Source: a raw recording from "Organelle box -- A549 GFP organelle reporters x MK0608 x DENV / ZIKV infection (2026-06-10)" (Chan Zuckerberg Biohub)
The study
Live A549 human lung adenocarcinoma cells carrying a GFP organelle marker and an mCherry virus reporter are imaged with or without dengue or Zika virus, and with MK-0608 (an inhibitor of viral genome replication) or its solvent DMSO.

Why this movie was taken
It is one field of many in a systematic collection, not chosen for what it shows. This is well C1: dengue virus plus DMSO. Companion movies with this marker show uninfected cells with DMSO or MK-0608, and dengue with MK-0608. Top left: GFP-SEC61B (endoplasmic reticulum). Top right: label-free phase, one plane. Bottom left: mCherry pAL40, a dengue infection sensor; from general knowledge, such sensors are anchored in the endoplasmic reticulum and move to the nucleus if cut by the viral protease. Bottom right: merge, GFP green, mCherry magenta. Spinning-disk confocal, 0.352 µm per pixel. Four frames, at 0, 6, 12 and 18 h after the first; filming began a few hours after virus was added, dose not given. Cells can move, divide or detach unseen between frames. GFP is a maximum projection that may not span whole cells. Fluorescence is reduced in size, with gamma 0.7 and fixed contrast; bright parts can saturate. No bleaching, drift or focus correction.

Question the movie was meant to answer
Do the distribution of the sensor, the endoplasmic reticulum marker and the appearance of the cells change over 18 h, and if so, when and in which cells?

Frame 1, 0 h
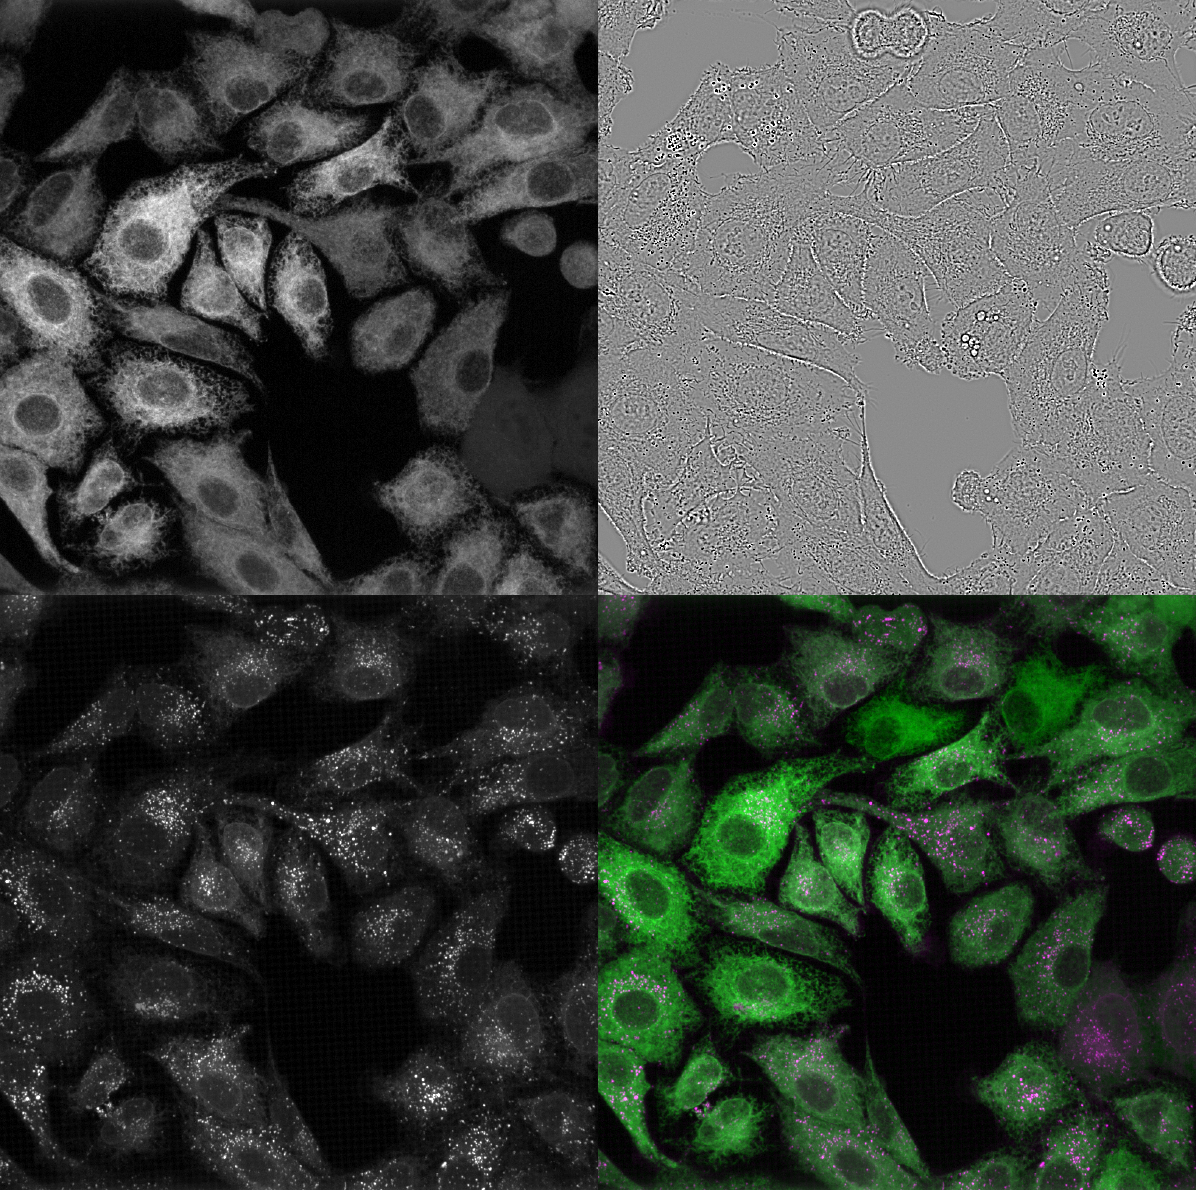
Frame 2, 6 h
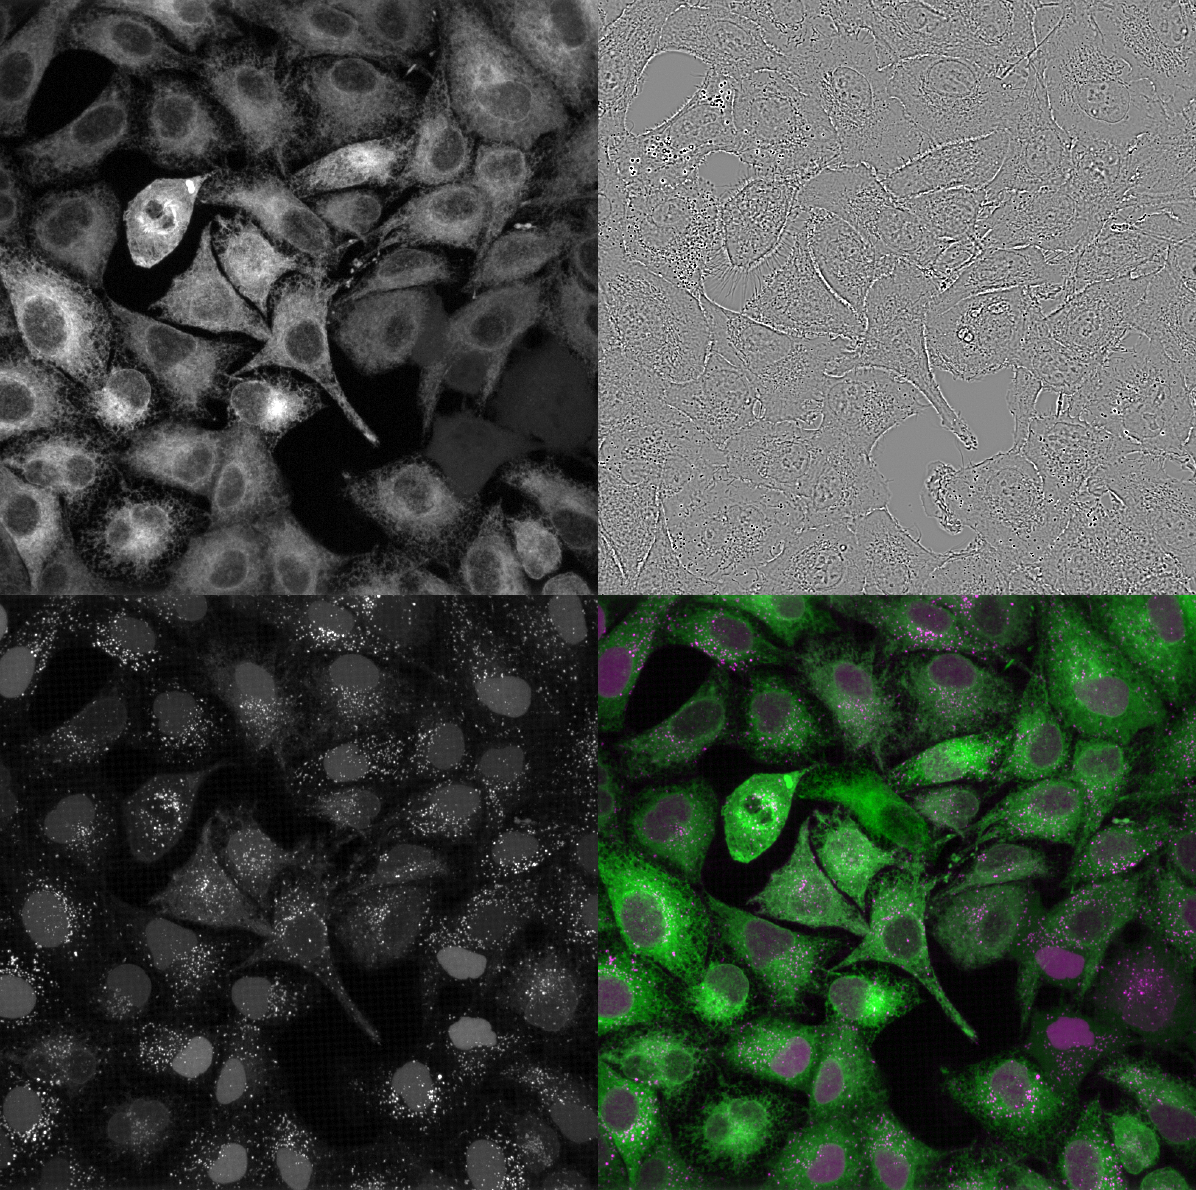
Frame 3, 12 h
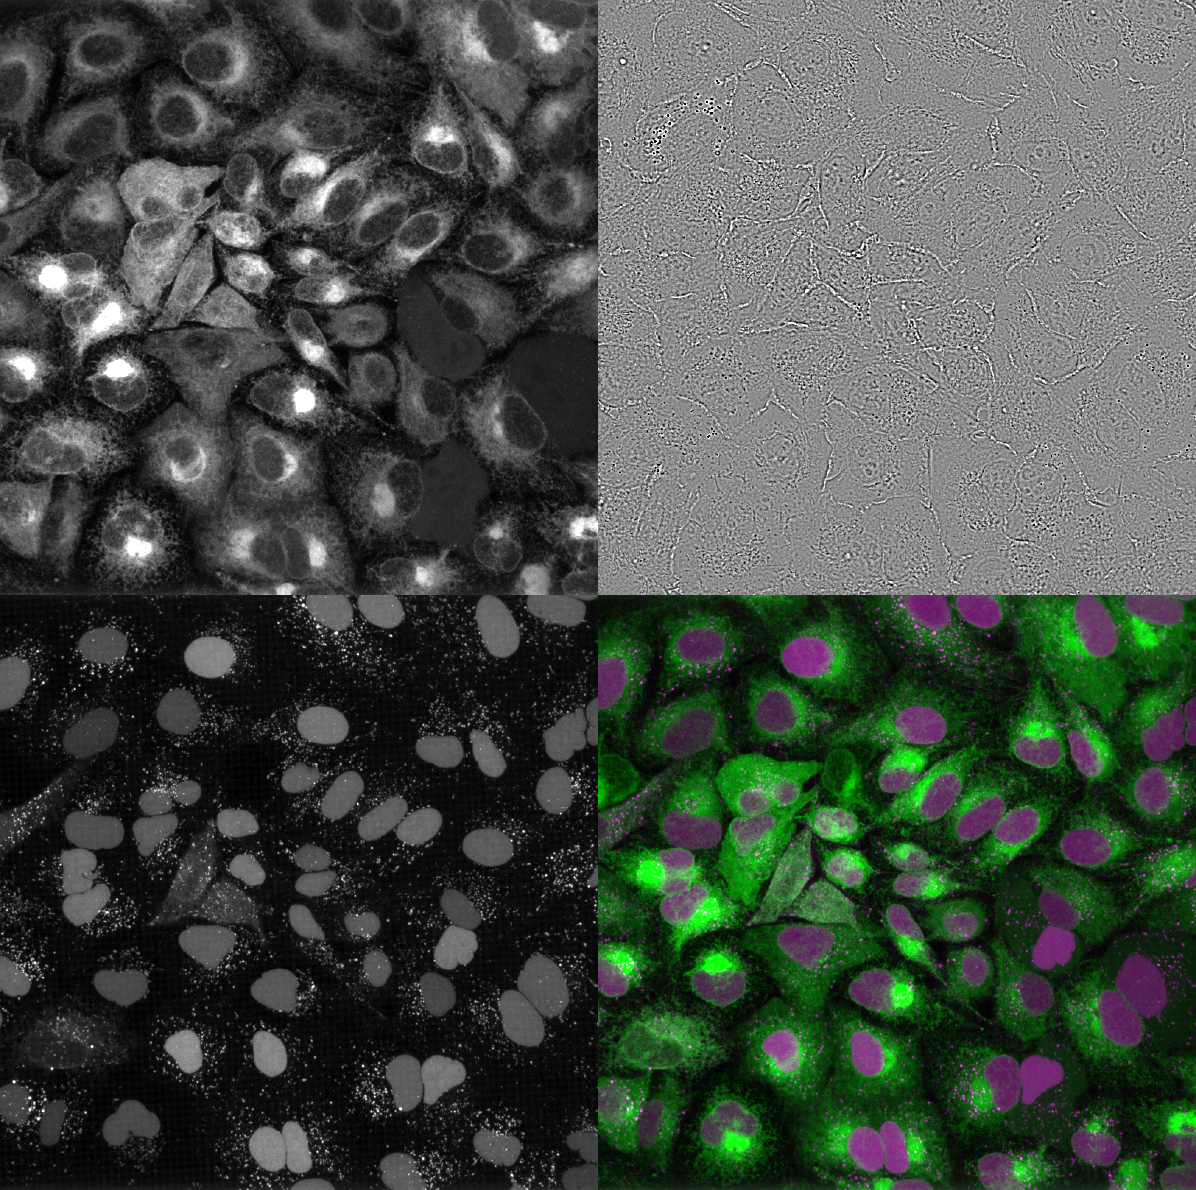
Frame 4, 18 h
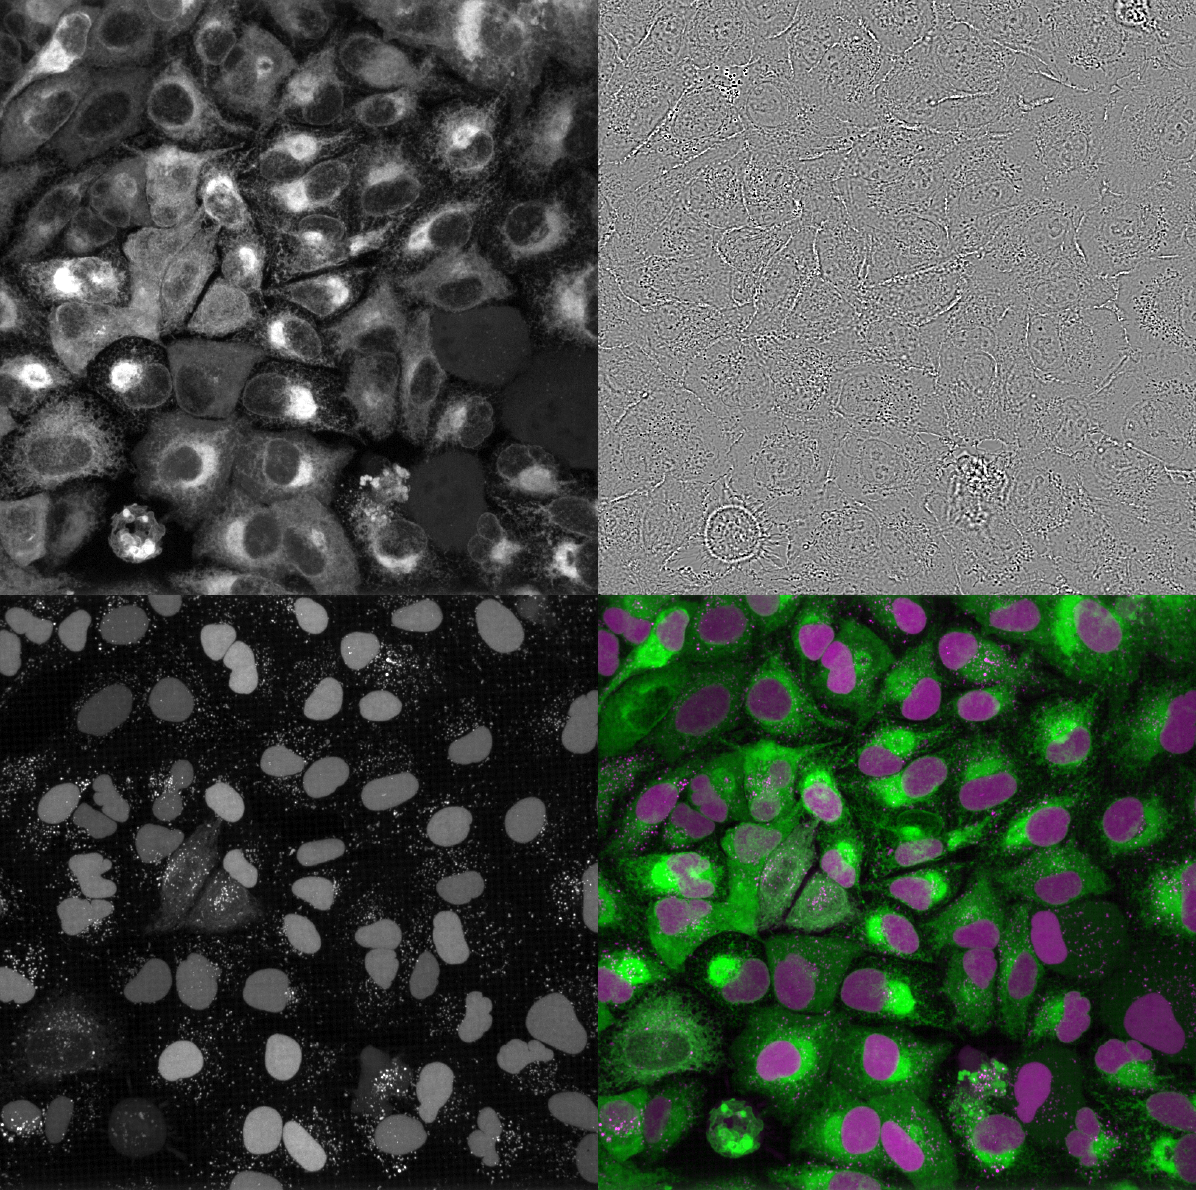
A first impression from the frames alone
A touching pair of cells shows no sensor release for at least 18 h amid infected neighbours. Seen: at 12 and 18 h both cells keep sensor in an ER-like pattern, unfilled nuclei and dispersed ER, while nearly all neighbours have nuclear sensor. Both express sensor, so lack of reporter is not the explanation. Inference: they may be sisters or clonal relatives sharing low entry, an antiviral state or a replication block, or they may have escaped infection by chance. Two holdouts in contact are less expected if escape is random, but one pair cannot establish this.

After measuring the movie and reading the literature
Two touching cells, possibly sisters, escape visible dengue
In one dengue-treated field, two touching cells among about 60 show no visible switching-on of the infection sensor at 12 and 18 hours; their size and brightness suggest, without proof, that they are daughters of one cell, so they may be one escape rather than two.

No division was filmed and no viral marker was stained, so neither kinship nor cause can be tested here. The spatial test did not establish clustering: five interphase holdouts among 208 cells in four fields of one well gave one adjacent pair against 0.21 expected (P=0.20).

What is seen is narrower and sound. The sensor is expected to leave the endoplasmic reticulum for the nucleus when cut by dengue protease (general knowledge; same design in PMC9640912). In C1_13 at 18 h, three of 60 counted cells are unreleased interphase cells, and two of them touch. Their nuclear/cytoplasmic sensor is 1.1-1.3 in hand-drawn masks, whereas filled nuclei have medians of 17 and 25 at 12 and 18 h. Sensor is plentiful and the GFP is dispersed. One cruder reading, 2.16, lies above the uninfected maximum of 1.59, and the lowest filled objects reach 1.2-2.0. Slight or beginning release is not excluded.

The useful correction is to the counting. The first reader asked whether two holdouts in contact are unexpected. At 6 h a single cell, A, stands where the pair later appears. Its area, GFP and sensor equal the pair's sum to within 4-10%, and its sensor/GFP ratio matches both cells. Division between 6 and 12 h is the likeliest account, about 65%. It would make the pair one escape, not two. Against it, sensor totals rose in the other intervals, the same ratio drifted in cell B, and masks were drawn by hand. With the pair as one lineage, the inclusive clustering test gives P=0.34.

Why these cells escape is open. Touching neighbours are filled, so regional protection alone is unlikely. Absent or late infection by chance is simplest; an inherited state or a non-cleavable sensor would look similar.

Could image processing produce this? The contrast between a filled nucleus and whole-cell sensor is too large for display gamma, and the pair has neighbours imaged in the same frame, which argues against focus or bleaching. But GFP is a maximum projection that may miss depth, the sensor's projection is not stated, and overlying cytoplasm can raise a nuclear reading. These limits affect the ratios near 1-2 and the apparent conservation more than the basic observation. Six-hour sampling hides any division.

Uneven dengue infection between cells is known (PMC5826272), and nothing in the passages read concerns unreleased sisters. The literature check is incomplete. This is an ordinary residual-cell observation with a plausible sister relationship; frequent imaging followed by NS3 or dsRNA staining would decide it.

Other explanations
Origin of the pair, remaining 35%: (a) two unrelated or more distantly related cells that touch, about 20%. The spatial test does not exclude this: 5 interphase holdouts among 208 cells in four fields, 1 adjacent pair against 0.21 expected, within-field P=0.20, pooled 0.12. Adding the C1_1 mitotic duo: 2 pairs against 0.49, P=0.07 within fields, 0.03 pooled; collapsing the main pair to one lineage, P=0.34. The duo was added after looking, and pooling ignores field differences, so 0.03 is not evidence of clustering. (b) Pair = A and B, undivided and shrunken, about 15%. P1/A area is 0.50, P2/B GFP 0.42, and ratios differ (0.25 to 0.37); movement and ratio drift leave it possible. 
State of the pair: (c) regional protection alone is disfavoured, since touching neighbours are filled. (d) Non-cleavable sensor with virus present: not excluded. Lack of a bright perinuclear GFP mass argues weakly against advanced infection, because some released neighbours also have dispersed GFP. (e) Late infection with release just starting: not excluded (ratios above). (f) Recent division redistributing the sensor: possible at 12 h, less so at 18 h. (g) Lack of reporter or saturation: not supported. Focus and depth: see full report.

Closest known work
PMC9640912 (opened, passages), nearest: ER-anchored dengue-protease reporter FlavER, U2OS, imaged every 20 min; nuclear translocation begins about 8 h and is half-maximal about 14 h after infection, with increasing perinuclear ER signal. Same: sensor logic, time scale, ER change. Differs: the passages read give no holdout or lineage analysis. PMC5826272 (opened, passages): dengue/Zika single-cell RNA-seq in Huh7, extreme heterogeneity, infected fraction rising with time, no uninfected cells recovered late. Same: uneven infection. Differs: no position or lineage. PMC13307960 (preprint, opened, passages): heritable innate-immune gene expression in macrophage clones; no dengue or sister infection outcome in those passages. PMC4697819 (not opened, search opening only): phage-free sublineages in Salmonella, an analogy. Left as new: one touching, possibly sister, pair without visible release; a single case.

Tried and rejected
Automated low-intensity patch detection returned mostly nuclear rims, puncta and mitotic cells, so holdouts were chosen by eye; no blinded or second count was made. Nuclear counts above threshold cannot measure release at 0-6 h, as they also return 30-40 objects in uninfected cells. B at 6 h cannot be called released: sensor ratio 1.99 but GFP ratio 1.25. Divided by GFP ratio, A and B at 6 h are alike (about 1.5 and 1.6), the pair is 1.2-1.4, and cell C is about 2.7 despite a raw 1.12; so this normalisation does not cleanly sort release and was not used. The idea that B is A's sister (areas 3063 and 2892, sensor 354 and 350 at 0 h) and gave rise to the two filled cells S1/S2 was not kept as a finding: (S1+S2)/B is 0.64 in area, 0.80 in GFP, 1.40 in sensor. Cell C was not tested by mask as a parent of the pair. A final search on sibling-cell infection was refused for quota, so novelty is incompletely checked.

